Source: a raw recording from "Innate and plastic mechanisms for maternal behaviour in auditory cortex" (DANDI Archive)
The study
Mouse pups away from the nest emit ultrasonic distress calls, and virgin females can learn to retrieve them while co-housed with a mother and litter. The authors image calcium in excitatory or inhibitory neurons of female auditory cortex during tones, pup calls and tempo-morphed calls, asking how much sensitivity to calls is innate and how experience and oxytocin shape it.

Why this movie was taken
It is one of many recordings comparing pup-experienced and pup-naive females; nobody chose it for what it shows, and it may be uneventful. It shows the left auditory cortex in vivo of a co-housed virgin female (C57BL/6) while prototypical calls (those with the most common interval between syllables) were played; sound times are not stored. Single grey two-photon panel: a calcium indicator (type not recorded) in excitatory neurons; cells brighten as calcium rises with firing. The clip has 232 frames, about 0.26 s apart (59.14 s), from raw frames 337-570 of 1220. A 3-frame running mean (0.8 s) blurs fast changes. Slight spatial smoothing, fixed contrast, gamma 0.7; no motion or bleaching correction. Scale unknown; the picture may be rotated or mirrored.

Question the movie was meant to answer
Do excitatory neurons in an experienced female's auditory cortex change in calcium while prototypical pup calls are played, and if so which cells and when?

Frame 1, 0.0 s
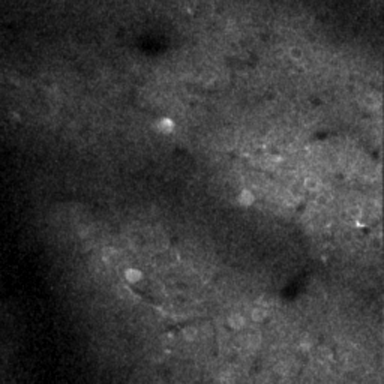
Excitatory neurons of the auditory cortex sit here in a mesh of their own dendrites and axons, and the diffuse glow between cell bodies is that neuropil, which also carries the indicator. When a neuron fires, voltage-gated channels admit calcium, the indicator binds it and brightens within a fraction of a second, then fades over about a second as pumps clear the calcium. Sound reaches these cells through the thalamus and local circuits, while inhibitory neurons, unlabelled here, restrain and time their firing. The experiment asks whether pup calls at their usual tempo drive these neurons in a female that has lived with a litter.

At this moment most cells look quiet: several somata show as faint rings, with indicator in the cytoplasm around a darker nucleus, barely above the neuropil. Three or so somata are brighter and filled in. They may be active, but indicator that has entered the nucleus, often seen in strongly expressing cells, would look the same, so one frame cannot decide. Blood vessels exclude the indicator and leave dark spots and lines, and the broad dark band is probably the shadow of a surface vessel, so dimness there need not mean silence.

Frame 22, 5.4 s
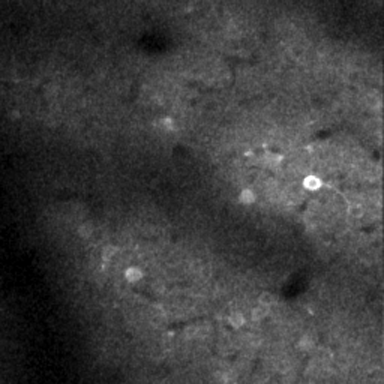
One excitatory neuron has just fired strongly, most likely a burst. Its soma was a faint, steady ring through 4.6 s, and by 5.4 s it far outshines its neighbours. Its nucleus stays darker, so the calcium signal is mainly cytoplasmic, as expected of a healthy cell. A thin curved process lights up with it, probably a dendrite invaded by back-propagating spikes, though an axon is possible. The rise is far too large for a focus shift. Adjacent somata stay dim, but the neuropil across the tissue is about 5-10% brighter than in the first seconds, so this cell may be riding on wider input; in visual cortex, neuropil calcium reflects the pooled activity of many axons and dendrites [PMC5519560]. Whether a call drove it cannot be told without sound times.

A cell at the tissue edge flared near 2.8-3.3 s and then dimmed. It probably fired, although resting rings blurred at that moment, so a plane shift may have helped expose it. The bright cell beside the vessel shadow faded over the first 2-3 s, which suggests it was ending a calcium transient at the start. The other two filled somata changed much less, favouring high resting signal or nuclear indicator. Brief flashes in small neurites, at 0 s and near 4.9 s, probably mark activity in processes whose somata lie elsewhere.

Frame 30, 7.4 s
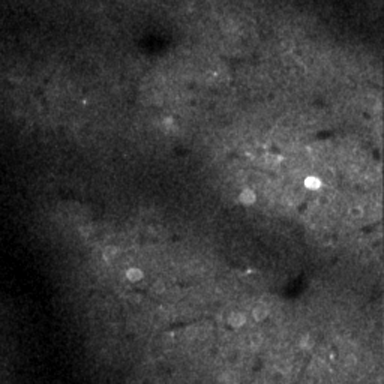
The excitatory neuron that fired is still loaded with calcium, and the signal now includes its nucleus. Between 5.4 and 5.6 s the dark centre filled in, and it is still as bright as its surroundings as the soma comes down from clipping. Calcium probably entered through nuclear pores and met indicator there, as it can in hippocampal neurons [PMC1950097], though out-of-focus cytoplasm may add to it. The soma stayed at its brightest through about 6.9 s, so more spikes probably followed the first burst, and by 7.4 s it had begun to decline.

Its curved process peaked near 6 s, faded steadily and had almost vanished by 7.4 s, well before the soma. A thin process clears calcium faster because it has much membrane for little volume.

No other soma shows a comparable rise, but the neuropil stayed raised across the tissue to about 6.9 s and has fallen back by 7.4 s. Isolated specks, including one in the vessel shadow, are probably separate neurites or boutons. If a call was playing, somatic responses were very sparse although the surrounding input may have been broader.

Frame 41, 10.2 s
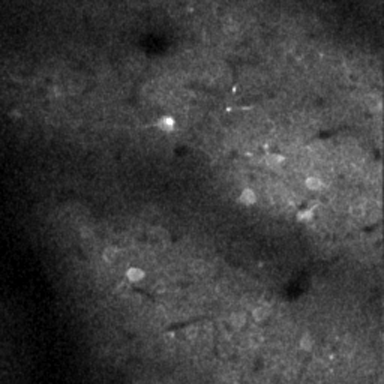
The activity has passed to other excitatory neurons, one after another. A cell at the edge of the vessel shadow began to brighten by 8.4 s and peaked near 9.2 s, showing a multipolar soma with several processes. These are most likely dendrites carrying back-propagating spikes. By 10.2 s most had faded while the soma was still visible, which fits faster clearance from thin processes. The neuron beside the shadow that was bright at the start then rose again sharply between 9.7 and 10.2 s, with a thin process glowing beside it, so it is repeatedly active.

Onsets over a second apart exceed the averaging blur, so these cells did not fire together. They could follow different parts of a call or fire spontaneously. Between them, bright spots and a short neurite segment came on together, perhaps parts of one process crossing the plane.

The first neuron has cleared most of its calcium. Its centre is still closer in brightness to its rim than at rest, although nothing is clipped now. That favours calcium having entered the nucleus and leaving it slowly, rather than clipping alone.

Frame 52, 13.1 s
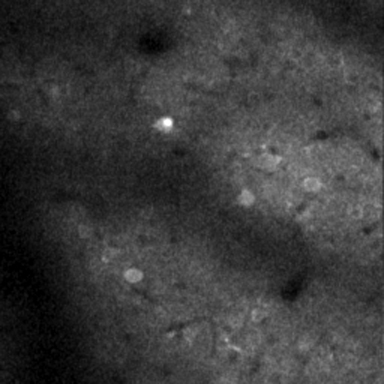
Several excitatory neurons fired within about two seconds while the neuropil rose by about 10% across the tissue, which suggests input shared by many cells. The neuron beside the vessel shadow probably kept firing: it was brightest near 10.8-11.3 s and still has an intensely bright core at 13.1 s, over 3 s after onset. One burst should fade sooner, so repeated spikes are likely, although clipping hides the detail and strong calcium loading could slow clearance. Its thin process was almost gone by 13.1 s.

A previously indistinct neuron farther from the shadow lit up at 10.8 s as a ring with a fine process, was fading by 11.3 s, and had merged into the neuropil by 12.5 s. The neuron that burst near 5 s fired again more weakly, rising from 11.3 s to a peak near 11.8 s before it had fully recovered. Both kept dark nuclei, so moderate signals stay mainly cytoplasmic. Across the shadow, one filled soma also brightened by about a third and fell back by 12.3 s, so its high resting signal does not mean silence.

The earlier neurite segments faded by 11.3 s, and a different one lit from 11.8 s. Strong somatic responses remain few and staggered, compatible with call responses, arousal or spontaneous network activity.

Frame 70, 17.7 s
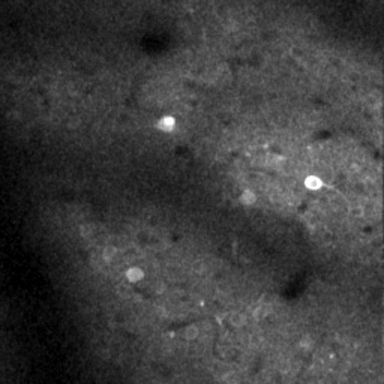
After about three seconds with little somatic activity, the excitatory neuron that fired near 5 and 11.5 s has burst again. Its soma was a weak ring through 16.1 s, outshone its neighbours by 16.9 s, paused near 17.2 s and brightened further by 17.7 s, so it probably added spikes to an initial burst. A thin, curved process now carries calcium away from the soma, most likely a dendrite invaded by back-propagating spikes, though an axon is possible. Its nucleus remains darker than the near-clipped cytoplasm.

The neuron beside the vessel shadow dimmed slowly to about 15.9 s, then regained a larger bright core by 17.7 s. It probably fired again before clearing its earlier calcium load. Across the shadow, one filled soma showed a short process at 16.1-16.9 s and is brightening by 17.7 s. The neuropil is rising throughout the tissue too. Together these favour shared input, from a call or a change of arousal, although tissue movement just before the burst may contribute.

A short neurite near the ring-shaped neuron glowed at 16.1 s and was gone by 16.9 s. Because it began before that soma's rise, it may belong to another cell.

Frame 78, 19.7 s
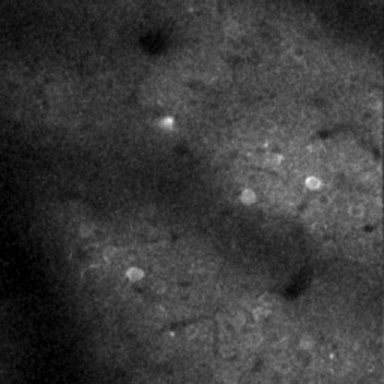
The network event is ending, and both strongly active excitatory neurons are clearing calcium, probably because their firing has slowed or stopped. The ring-shaped neuron stayed near its peak through about 18.2 s, then declined steadily; by 19.7 s its cytoplasm is only moderately bright around a darker nucleus. The neuron beside the vessel shadow also lost most of its intense core, mainly after 18.4 s. The filled soma across the shadow peaked near 17.9 s and fell back too, as did the neuropil, whereas the filled soma on the near side did not follow them. That mixture argues against a simple loss of focus and fits a shared input ending, though independent bursts could overlap.

The ring neuron's curved process faded by 18.4 s and was gone by 18.7 s, ahead of its soma, as expected of a thin process. Short neurites in the vessel shadow were lost at about the same time.

On the far side of the shadow, several thin, branching processes lit by 18.9 s and were fading by 19.7 s. They are probably dendrites of an active cell outside the plane, although a small plane shift may have brought them into view.

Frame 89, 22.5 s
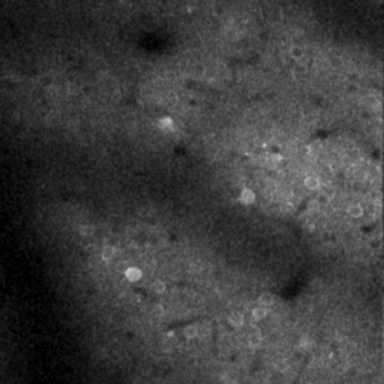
The two neurons that fired together are finishing their recovery, and no weakly labelled soma shows a convincing new burst. The ring-shaped neuron lost calcium steadily and is now a faint ring around a dark nucleus, close to its earlier resting look. Its fall took over four seconds, longer than one brief burst would usually need, so some late spikes or slow clearance of a heavy calcium load are likely. The neuron beside the shadow kept a weak core. The branching processes on the far side had largely gone by 20.2 s, consistent with a brief dendritic event, though a plane shift could contribute.

From 21.5 s the neuropil rises by about 5-10%, and the filled soma across the shadow brightens by about a third, as it did near 11 and 18 s while other cells fired. It may be answering the same recurring input, this time without the ring-shaped neuron. Several resting somata also appear as clear rings, and small vessels sharpen. Calcium cannot sharpen vessels, so the tissue probably moved into a different plane; the rings are not evidence of recruitment, and movement may add to the other rises.

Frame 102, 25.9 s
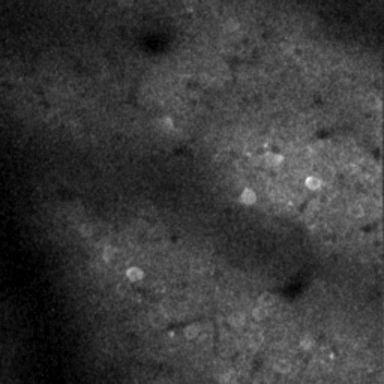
The lull in somatic firing ends with the ring-shaped excitatory neuron bursting again. Its soma was still a faint ring at 23.0 s, edged up by 23.6 s, shone strongly by 24.1 s and peaked near 24.6-24.8 s, so more spikes probably followed the first burst. By 25.9 s it had lost much of that calcium but stayed above rest. Its nucleus remained darker than the cytoplasm even at the peak. No long curved process lit up this time; the burst was weaker than those near 5 and 17 s, and that dendrite may also lie outside the plane.

Counting its smaller response near 11.5 s, this cell has become active at intervals of about 5-7 s, which shows repeated excitability but does not tie it to calls. The neuron beside the shadow, its earlier partner, kept dimming, so their previous overlap was not repeated, which weakens the case for consistent shared drive of these two. A soma beside a small vessel became slightly clearer from 24.8 s, but resting rings elsewhere blurred, so a plane shift could explain it.

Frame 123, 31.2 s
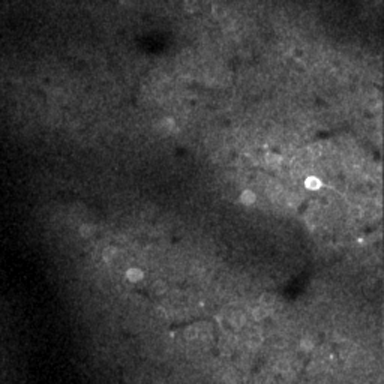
The same excitatory neuron has been active repeatedly and has just fired another strong burst. It was still clearing calcium at 26.1 s when it brightened again to about 26.9 s, most clearly in its rim, so it probably added a few spikes. An adjacent neuron appeared as a ring at the same time, 26.6-26.9 s, and was gone by 27.6 s; other rings did not sharpen, so the two may have shared a brief input. The first cell then fell to a faint ring by 28.7 s, made a still smaller rise near 29.7 s, and was low again at 30.2 s.

At 31.2 s its cytoplasm is near clipping around a darker nucleus, after a rise of under a second, and its thin curved process is lit again. That process did not light during the weaker burst near 24 s, which fits dendritic calcium growing with burst strength, though a slight shift in vessel outlines leaves the plane as an alternative. Large and small events together are irregular, so no steady rhythm links them to repeated calls.

A long, thin process far from these somata glowed around 29.4 s, when the neuropil was also slightly raised. Bright specks at 31.2 s are probably separate neurites or boutons. No other soma clearly joined the latest burst.

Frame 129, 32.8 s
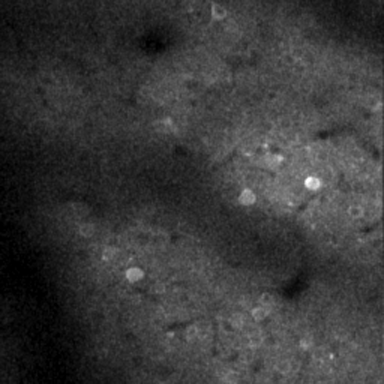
The excitatory neuron that burst is beginning to clear calcium while a second cell, at the tissue edge, responds. The first soma stayed near clipping to about 32.0 s, then declined. Its dark centre has largely filled in as the cytoplasm dims, so clipping alone cannot explain the loss of contrast. Delayed calcium entry into the nucleus is plausible, as is a different slice through the soma. Its curved process faded from 31.7 s and was gone by 32.5 s, while a faint process on another side appeared near 32.0 s. Vessel outlines changed then too, so the plane probably moved.

The edge neuron became distinct by 31.5 s and brightened to about 32.0 s, with a long, thin process visible nearby. That process had faded by 32.8 s while the soma remained, consistent with a modest calcium transient. Across the shadow, branching processes lit from 31.7 s and were gone by 32.8 s, much as near 18.9 s. Both episodes followed the repeating cell's burst, hinting at shared drive, but both also coincided with plane shifts.

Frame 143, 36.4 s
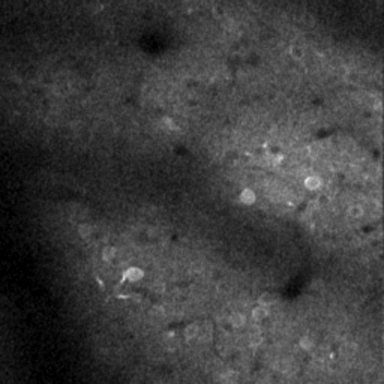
The filled soma across the vessel shadow now appears to fire, this time with its processes in view. By 35.8 s a faint process extended from it, and by 36.4 s that process and two nearby neurite segments shone, while the soma's rim brightened modestly around a duller centre. The segments are probably dendrites or axon of this cell weaving through the plane, though a neighbour could own them. The soma has brightened at several earlier moments without such processes, and high resting or nuclear indicator probably shrinks its visible calcium changes. The neuropil rose with it again, so shared input is possible.

The repeating neuron had been clearing calcium until about 34.6 s, then fired again, weakly, before full recovery. Its rim rose by 35.1 s, peaked near 35.8 s and was falling by 36.4 s, with the nucleus darker again. This onset came only about 4 s after the last, in keeping with its irregular intervals.

The edge neuron faded by 34.6 s. Small vessels and a resting ring sharpened later, so a plane shift may contribute to its loss and to the neurites' visibility, but probably not to the sharp late brightening alone.

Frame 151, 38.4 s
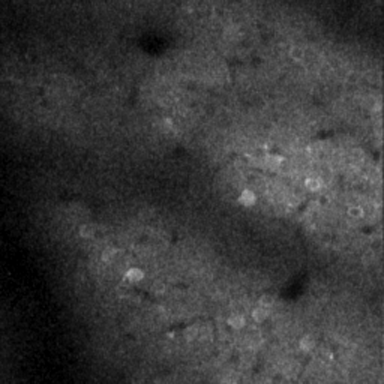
The filled neuron's event is ending: its process and the two neurite segments brightened slightly more to 36.6 s, then faded together, and by 38.4 s only traces remain beside a still bright soma. That shared time course favours the segments belonging to this one cell, clearing calcium after a brief burst. The soma dimmed much less, as expected if its high resting or nuclear signal masks small cytoplasmic changes. The fading began before the clearest plane change, so movement is probably not the whole cause.

The repeating neuron also recovered. It stayed bright to about 37.4 s, then fell to a modest ring around a dark nucleus by 38.1 s, with no new burst.

Its neighbour, a resting ring, sharpened by 38.4 s while small vessels changed outline and a distant ring blurred, so the plane probably moved. The same could explain two adjacent somata beyond the shadow looking fuller from about 37.1 s, though a weak calcium rise in one is possible.

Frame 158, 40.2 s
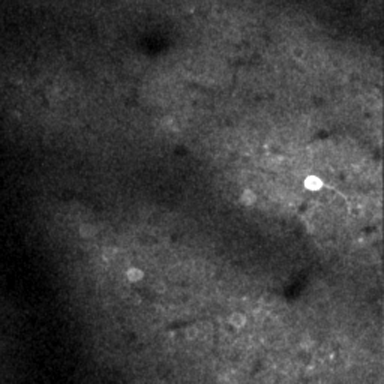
The repeating excitatory neuron has fired another strong burst, about 4.5 s after its last onset, and a soma beyond the vessel shadow is starting to brighten with it. The repeating soma was a modest ring at 38.9 s, edged up by 39.4 s, and by 39.9 s its cytoplasm was near clipping around a dark nucleus. By 40.2 s that centre had almost filled in, so spikes probably kept arriving, with clipping, out-of-focus cytoplasm or calcium entering the nucleus hiding the rest. The curved process lit by 39.9 s and is now bright farther along, most likely a dendrite invaded by back-propagating spikes. Without sound times calls cannot be credited.

Beyond the shadow, one of the two fuller somata became a bright ring from about 39.9 s and is gaining signal above its surroundings, while its neighbour blurred. Specks and the neuropil around it are brightening as well, so this is probably the start of a wider response. The neighbouring resting ring near the repeating cell had blurred by 39.4 s, before the main rise, so a plane shift also contributes.

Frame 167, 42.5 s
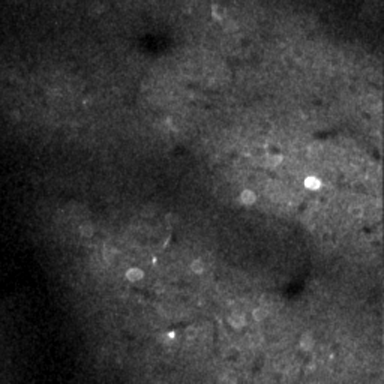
Activity has become widespread: with the repeating excitatory neuron still loaded, several other cells and the neuropil brightened together around 41-42 s. The repeating neuron stayed clipped through 42.2 s and only begins to dim at 42.5 s, so spikes probably continued after the first burst. Its curved process faded from 40.7 s and was nearly gone by 41.5 s.

Beyond the shadow, a neuron emerged as a ring at 41.0 s, peaked near 41.5-41.7 s and was fading by 42.5 s. Its soma tapers toward branching neurites that lit around it, one probably its dendrite, although the widespread segments suggest several cells contributed. A fuller soma nearby peaked near 41.0 s, a faint soma in the shadow appeared with it, and the edge neuron returned from 40.5 s, shortly after the repeating cell's burst, as near 31.5 s. The neuropil around the responding cells was about 15% above average at 41.2 s.

This coordination favours input shared by many cells, from a call, arousal or the local network. Vessel outlines shifted again and other rings appeared, so movement may have revealed some of them. A compact spot beside a small vessel, bright since 41.0 s, is probably a process crossing the plane, and a different neurite and spot lit by 42.5 s.

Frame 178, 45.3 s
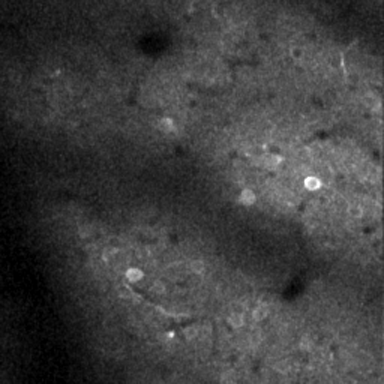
Activity is building again on both sides of the vessel shadow, and the repeating excitatory neuron has fired before fully clearing its last calcium load. Its soma dimmed steadily to a moderate level at 45.1 s, then its cytoplasm brightened sharply by 45.3 s around a nucleus that stayed darker. That fits fresh calcium entering from a new burst, about 5.5 s after the previous onset, so its intervals remain irregular.

Across the shadow, a long curved process lit by 44.8 s and persists, probably a dendrite carrying calcium. It begins close to a filled soma that brightened over the same second by about a third, so it may belong to that cell, although contact is not clear. Both rose before the repeating neuron, as did the neuropil, which suggests input reaching the network before that cell fires rather than spreading from it. Another thin process near the tissue edge was faint at 44.8 s and clear at 45.3 s. Vessel outlines changed meanwhile, so movement may have helped reveal both processes.

The earlier neurite and its neighbouring spot were gone by 43.5 s, consistent with brief local calcium events.

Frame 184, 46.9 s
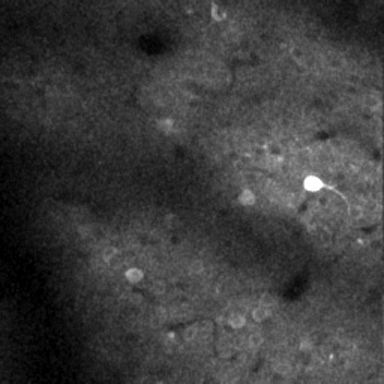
The repeating excitatory neuron is in one of its strongest discharges so far, within the largest neuropil rise yet, which peaked near 45.8 s at about 15-20% above average. Its darker centre vanished by 45.6 s, and the whole soma stayed clipped through 46.9 s, too long for a single spike; clipping hides whether calcium truly filled the nucleus. Its curved process lit with the soma, looked thickest and forked near 45.8-46.3 s, then began to dim. The continuous, thick stem that thins outward favours a dendrite carrying back-propagating spikes, although axons also branch.

The edge neuron lit again as a looped rim from 45.6 s and was brightest near 46.3-46.6 s, now its third rise just after a burst of the repeating cell. That repetition favours input shared by the two cells or a connection between them. The filled soma near the repeating cell did not join. The filled soma across the shadow, the long process beside it and the process at the tissue edge all faded as this cell surged, so their activity overlapped mainly its onset. Vessel outlines changed from 46.1 s, so movement may have hastened the loss of the thin processes.

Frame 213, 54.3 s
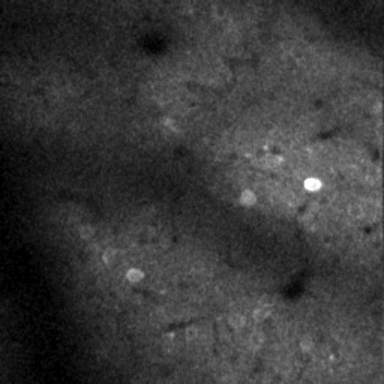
The repeating excitatory neuron has gone through almost a full cycle of recovery and renewed firing. It stayed clipped to about 49 s, then cleared calcium to a moderate ring around a darker nucleus by 51.7 s. It rose again from about 52.2 s and by 53.0 s was clipped with its curved process relit, a burst about 7 s after its last onset. By 54.3 s the process is gone and the soma's centre is just dimming again. This repeated order, process first and soma later, fits faster clearance from the thin process.

The ring-shaped neuron across the vessel shadow that fired near 41.5 s reappeared at 48.1 s and was gone by 49.4 s, probably a brief calcium transient, though a plane shift is possible. The spot beside a small vessel flashed near 51.2 s. Thin branches near the tissue edge at 51.7 s and the long process near the filled soma at 52.2 s lit before or at the start of the repeating cell's burst, and had gone by 53.0 s, much as near 45 s.

The edge neuron had faded through 48-50 s and returned faintly near 53.3 s, again within about a second of the repeating cell's burst. The filled somata changed little here. Strong firing remains concentrated in one cell, but others keep recurring around it.

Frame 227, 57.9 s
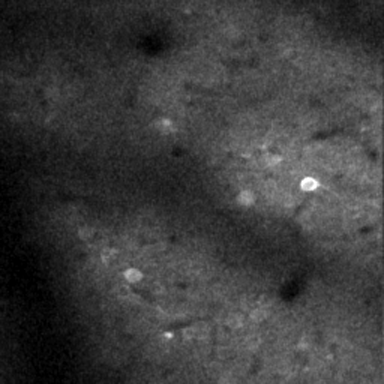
The repeating excitatory neuron has completed one more cycle of clearing calcium and firing again. With no clear sign of new spikes, its soma dimmed from clipping at 54.3 s to a moderate, weakly ringed level at 57.3 s, still above rest. By 57.9 s its cytoplasm was near clipping around a darker nucleus, and a thin process was lit again, probably a dendrite carrying back-propagating spikes. This onset came about 5-6 s after the last, within its irregular range.

The filled soma across the shadow brightened by about a fifth near 57.3 s, with a short process clear at its base, and began to dim as the repeating cell rose. The neuropil was rising too, so network input may again have preceded this cell's burst. A spot beside a small vessel also brightened by 57.9 s, which could be local activity or a structure moving into view.

The whole tissue shifted as this burst appeared, and a nearby resting ring blurred. A shift cannot easily explain so large a rise, but several earlier bursts also came with shifts, so the animal's movement or arousal may drive this cell as plausibly as calls.

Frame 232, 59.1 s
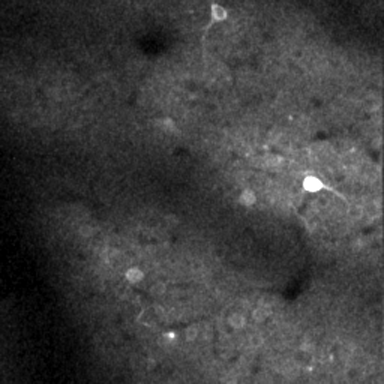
The recording ends with the repeating excitatory neuron discharging hard and the edge neuron joining it once more. The repeating cell was clipped throughout by 58.1 s and still is at 59.1 s, so spikes probably kept arriving. Its curved process thickened at the base and lit farther out by 58.4 s, as expected of a dendrite carrying back-propagating spikes.

The edge neuron was barely visible at 58.4 s, a ring by 58.6 s, and at 59.1 s shows its strongest signal of the clip, around a dark nucleus, with calcium visible farther along a long process. Vessel outlines changed and resting rings sharpened at 58.6 s, so movement helped reveal it, but its continued brightening afterward favours a real response. It has now brightened within about a second after each of the repeating cell's last five strong bursts, near 31, 40, 45, 52 and 58 s. Thin neurites beside the vessel shadow from 58.6 s, and near the persistently bright spot at 59.1 s, are less certain.

That repetition makes chance overlap less likely and favours shared drive from calls, arousal or the local network, or a connection between the cells; the neuropil is raised again too. Across the clip, strong somatic signals stayed few and dominated by one cell, within recurring network-wide rises, and their tie to calls remains untested without sound times.

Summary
Excitatory neurons of auditory cortex receive sound through the thalamus and local circuits, under inhibitory restraint. Firing admits calcium, which brightens the indicator until pumps clear it. Here strong somatic firing was sparse, but the neuropil across the tissue rose and fell together by about 5-20%, peaking near 5.6, 11, 18, 22.5, 31.7, 36.6, 41, 46 and 58.6 s. One neuron dominated, with eight strong bursts starting near 5, 16.3, 24, 31, 39.6, 45.2, 52.2 and 57.8 s and weaker ones near 11.5, 26.7, 29.7 and 35.5 s. A process, probably a dendrite carrying back-propagating spikes, lit in most strong bursts and faded before the soma. The nucleus filled late and emptied slowly.

A neuron beside the vessel shadow, already bright at 0 s, was strongly active from about 10 to 18 s, had mostly cleared by 24 s and later showed only small rises. An edge neuron brightened just after each of the last five strong bursts. Near 41 s several somata and many neurites lit together. One filled soma stayed fairly steady; the other brightened repeatedly with the neuropil. Tissue movement repeatedly changed which rings and neurites were visible.

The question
The movie answers this partly. Some excitatory neurons clearly changed in calcium: the repeating neuron is a faint ring at 0.0 s, near-clipped at 17.7 s, bright at 32.8 and 42.5 s, and clipped at 59.1 s. The neuron beside the shadow is bright at 17.7 s and dim from 32.8 s. The edge neuron is visible at 32.8 s and clearest, with its process, at 59.1 s.

Whether calls caused these changes is not answered. Sound times are missing, and the repeating neuron's events came at irregular intervals of about 2-7 s, some alongside tissue shifts. Neuropil fluctuations of similar size also occur in a recording of this mouse with tempo-morphed calls and in one from a pup-naive female, so they do not by themselves show a response to these calls or an effect of experience.

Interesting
1. Neuropil far from the repeating neuron tended to rise when it fired, so its bursts may be the visible tip of input reaching many cells. Neuropil calcium elsewhere reflects pooled axons and dendrites [PMC5519560]. Confidence is moderate in the neuropil rises and low in the link: it was only borderline against time-shifted data, and movement or out-of-focus light may contribute. Motion-corrected recordings aligned to sound, running and pupil size, with silent trials, would test it.

2. The edge neuron brightened within about a second after each of the repeating neuron's last five strong bursts, but not clearly after the first three. This could mean shared input or a connection that became effective, or a plane that only later included the cell. Confidence is moderate in the coincidence and low in the cause. Volumetric imaging over many trials, with stimulation of the repeating cell, would test it.

3. The filled soma across the shadow rose by up to a third near 11, 18, 22 and 45 s, and lit processes near 36 s while its soma changed modestly. Indicator inside the nucleus or high resting calcium could mask such firing. Confidence is moderate, since focus changes may contribute. Nuclear-excluded indicator, or simultaneous electrical recording, would show whether such cells are wrongly scored as unresponsive.

